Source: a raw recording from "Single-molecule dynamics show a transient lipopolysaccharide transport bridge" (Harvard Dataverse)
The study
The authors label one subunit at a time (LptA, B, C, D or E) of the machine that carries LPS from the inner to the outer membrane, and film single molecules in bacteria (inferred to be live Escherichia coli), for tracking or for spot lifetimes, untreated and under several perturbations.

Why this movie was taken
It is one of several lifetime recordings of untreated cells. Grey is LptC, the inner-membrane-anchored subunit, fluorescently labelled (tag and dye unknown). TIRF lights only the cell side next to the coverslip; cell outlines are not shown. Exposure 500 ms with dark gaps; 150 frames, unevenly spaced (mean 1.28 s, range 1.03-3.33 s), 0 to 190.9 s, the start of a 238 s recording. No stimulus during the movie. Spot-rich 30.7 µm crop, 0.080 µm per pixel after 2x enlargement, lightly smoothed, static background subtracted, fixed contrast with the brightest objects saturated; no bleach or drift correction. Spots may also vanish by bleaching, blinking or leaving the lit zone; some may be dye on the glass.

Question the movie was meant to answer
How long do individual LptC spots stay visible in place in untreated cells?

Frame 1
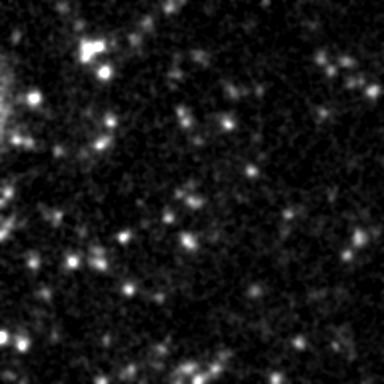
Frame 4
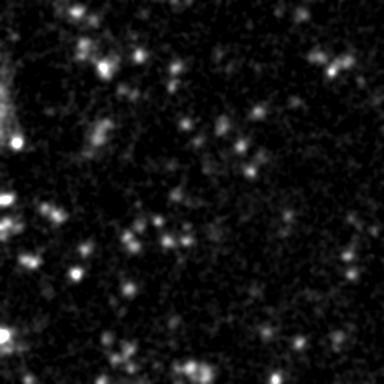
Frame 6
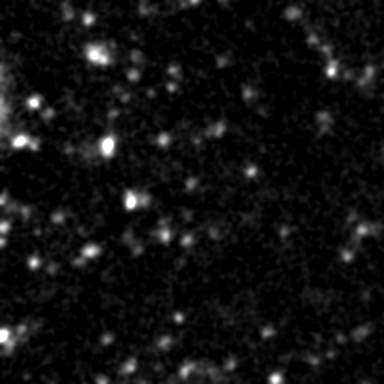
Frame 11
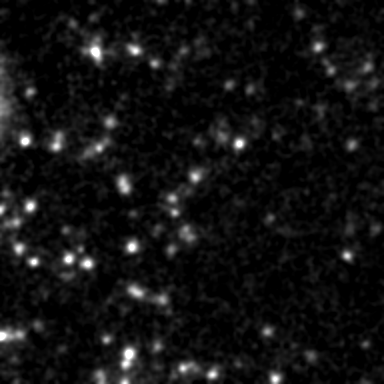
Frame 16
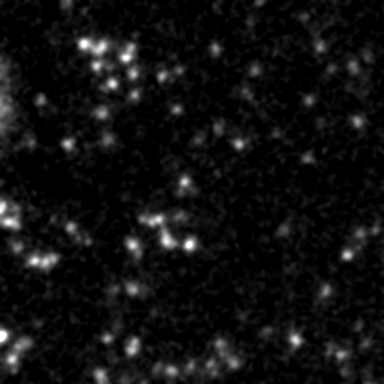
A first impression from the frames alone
Held LptC is lost far faster than the labelled pool decays, so bleaching may not end most holds. From my summary counts, total signal halves and spots fall from about 45 to 30 per frame over 150 exposures. That is a pool loss of roughly 0.3-0.5% per exposure. Stays that reach 8 exposures survive about 10 more, a loss near 10% per exposure, about twentyfold faster. A held molecule stays in the light while mobile ones share their time with unlit membrane, so it should bleach faster than the pool, but probably severalfold rather than twentyfold. Reversible blinking would bring signal back to the same site, yet ended holds refill no more often (6-7%) than control sites (6%). Together this favours real release, or exit from the lit zone, for many endings. It pulls against the summary's hint that exposure-limited survival means bleaching. New label, recovery from long dark states, uneven light or residual background could hide faster bleaching, and tracking losses could inflate the hold loss.

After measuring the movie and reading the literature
Bleaching probably ends few LptC holds
LptC spots held in place for 10 seconds or more are as common in two movies that gave them about 2.5 times as many exposures, so dye burn-out probably ends only a minority of holds, but whether LptC lets go, blinks or is just lost by the tracking is not shown.

LptC anchors the inner-membrane end of the bridge that carries LPS outward. When a still LptC spot vanishes, it may have let go or its dye may have died. The first reader saw still spots lost about twenty times faster than the whole labelled pool fades, and favoured real departure.

What is missing comes first. There is no fixed-cell bleaching movie, no per-frame timing for the gap-length test, and no record of the light used on the other days. My attempt to see released molecules nearby failed its own control.

The contrast is there: 45 of 49 main-movie stays that reach 8 exposures end, at 0.114 per exposure, while spot numbers fall by 0.24%. It repeats in 5 of 5 other LptC movies. In the main movie the loss behaves like one rate: flat after age 8 and rising when frames are skipped. That alone would suit bleaching. In 4 of 6 movies it does not rise, so there the figure of about 10% partly reflects where stays are cut.

The useful test compares movies by light received. On a common 1.25 s clock, holds of at least 10 s contain 4.6-7.5% of detections in four gapped movies and 6.2-7.7% in two 0.5 s movies, although the latter took about 2.5 times as many exposures. The ratio is 1.16 [0.85-1.56]. A 10% bleach predicts 0.33, and implanting one gave 0.14-0.38. If light per exposure was equal, which similar pool loss supports but does not prove, bleaching is at most about 2.4% per exposure. It is then probably a minority of endings. Two stream movies from other days are a thin base, and stays beyond 20 s are too few to bound it.

Release does not follow. The claim that ended holds do not refill is partly wrong: about 23 of 40 main endings have a detection at the same point within 20 frames, against 7% nearby. Many are broken tracks. After clean endings, brief returns follow 7 of 19 in main and 39 of 107 over six movies, but none of 10 in one movie, and lasting returns only 10 of 107. Against random detection sites, re-use is only twofold in main and absent in other6. Tracking loss, blinking, leaving the lit zone and true release remain unseparated.

Cropping, clipping and crowding could inflate the pool contrast, less readily the equal abundance.

The source could not be opened; its title already says the bridge is transient. Separating bleaching from unbinding by dark gaps is established (PMC7000831). Only its application to LptC is left as new.

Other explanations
1. Uniform bleaching near 10% per exposure, main cause. For: post-8 loss per exposure is alike at 0.5 and 1.28 s; main fits a single rate. Against: hold abundance under 2.5x the exposures, with an implanted positive control. About 10%; it survives if stream exposures were much dimmer.
2. Bleaching at very uneven rates. For: broad lifetimes in 4 of 6 movies. Against: same abundance test, 2 stream movies only. About 10%.
3. Tracking or detection loss. For: 4-9% of frames missed inside tracks; some traces of the 16 longest main tracks continue their plateau past the end; three-frame returns fall from 10 of 40 to 1 of 19 when only clean endings are kept. Against: many traces step cleanly to background; continued-signal scoring was barely above passers (0.42 against 0.34). About 30%.
4. Reversible blinking. For: brief returns after clean endings, 39 of 107, within 1 px and fading with lag in main (0.25 to 0.064). Against: lasting returns 10 of 107; none in other6 (0 of 10). About 15%.
5. Real release, or exit from the lit zone. For: loss follows time rather than exposures. Against: no escaping spot shown, and a dropout that happens per unit time would look the same. About 35% together, most of it release.
6. Glass-bound dye or aggregates: long stays in other2; dropping sites occupied >60% leaves main unchanged.
7. Drift: under 1 px between movie thirds; not the general cause.

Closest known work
Nearest opened: PMC7000831 (passages). Same: bleaching and dissociation look alike in tracking and are separated by varying the dark gap; power-law survival noted for LacI and TetR. Differs: transcription factors on chromatin, with designed dark-gap series. Left as new: only the application to LptC, with a bound from 4 gap and 2 stream movies.
PMC4968397 (opened, passages). Same: TIRF track lifetimes set mainly by leaving the lit zone rather than bleaching. Differs: CaMKII in mammalian cells, with a measured immobile-dye bleach rate.
PMC10842706 (source; could not be opened): same movies and question; bleaching treatment unknown.
PMC11458178 (opened, passages): LptB2FGC export; cites the source, no single-molecule lifetimes found.
PMC12738788 (opened, passages) and PMC13742822 (opened, only 1,786 characters held): Lpt structures; no lifetime match.
PMC9926182 (not opened, abstract): yeast tracking at several intervals for residence times.

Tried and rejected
- Local-signal conservation after a hold ends: passers gave the same profile, so no power.
- Loss against gap length inside the movie: no per-frame times.
- Dose-matched loss per step (0.107 gap, 0.093 stream; checks allow bleaching up to 0.04-0.41 of the loss): weak when lifetimes are broad; the abundance test replaces it.
- My own earlier claim that thinning leaves the loss flat everywhere: wrong for main and other3.
- My own earlier estimate of 1-2% bleaching from rarer long stays: dropped after chance correction.
- Continued-signal scoring of endings: control nearly as high.
- Folder other8 was present without my opening it (taken to be LptB); not counted.

COULD THE PROCESSING HAVE MADE IT? The crop was chosen spot-rich, clipped at black and white, and lightly smoothed, and fewer than 150 of 189 or 400 frames are shown. Clipping hides dim molecules and can shift the pool loss (the mean includes fading background: 0.50% against 0.24% for spots) and can break tracks of dim holds. Crowding may keep spot counts high and understate pool loss. TIRF projects one cell side, so vertical exit looks like an ending. Contrast differs between movies, so thresholds are not equivalent; two thresholds gave the same abundance ratio. These could inflate the 25-50x ratio; they do not readily explain equal hold abundance.

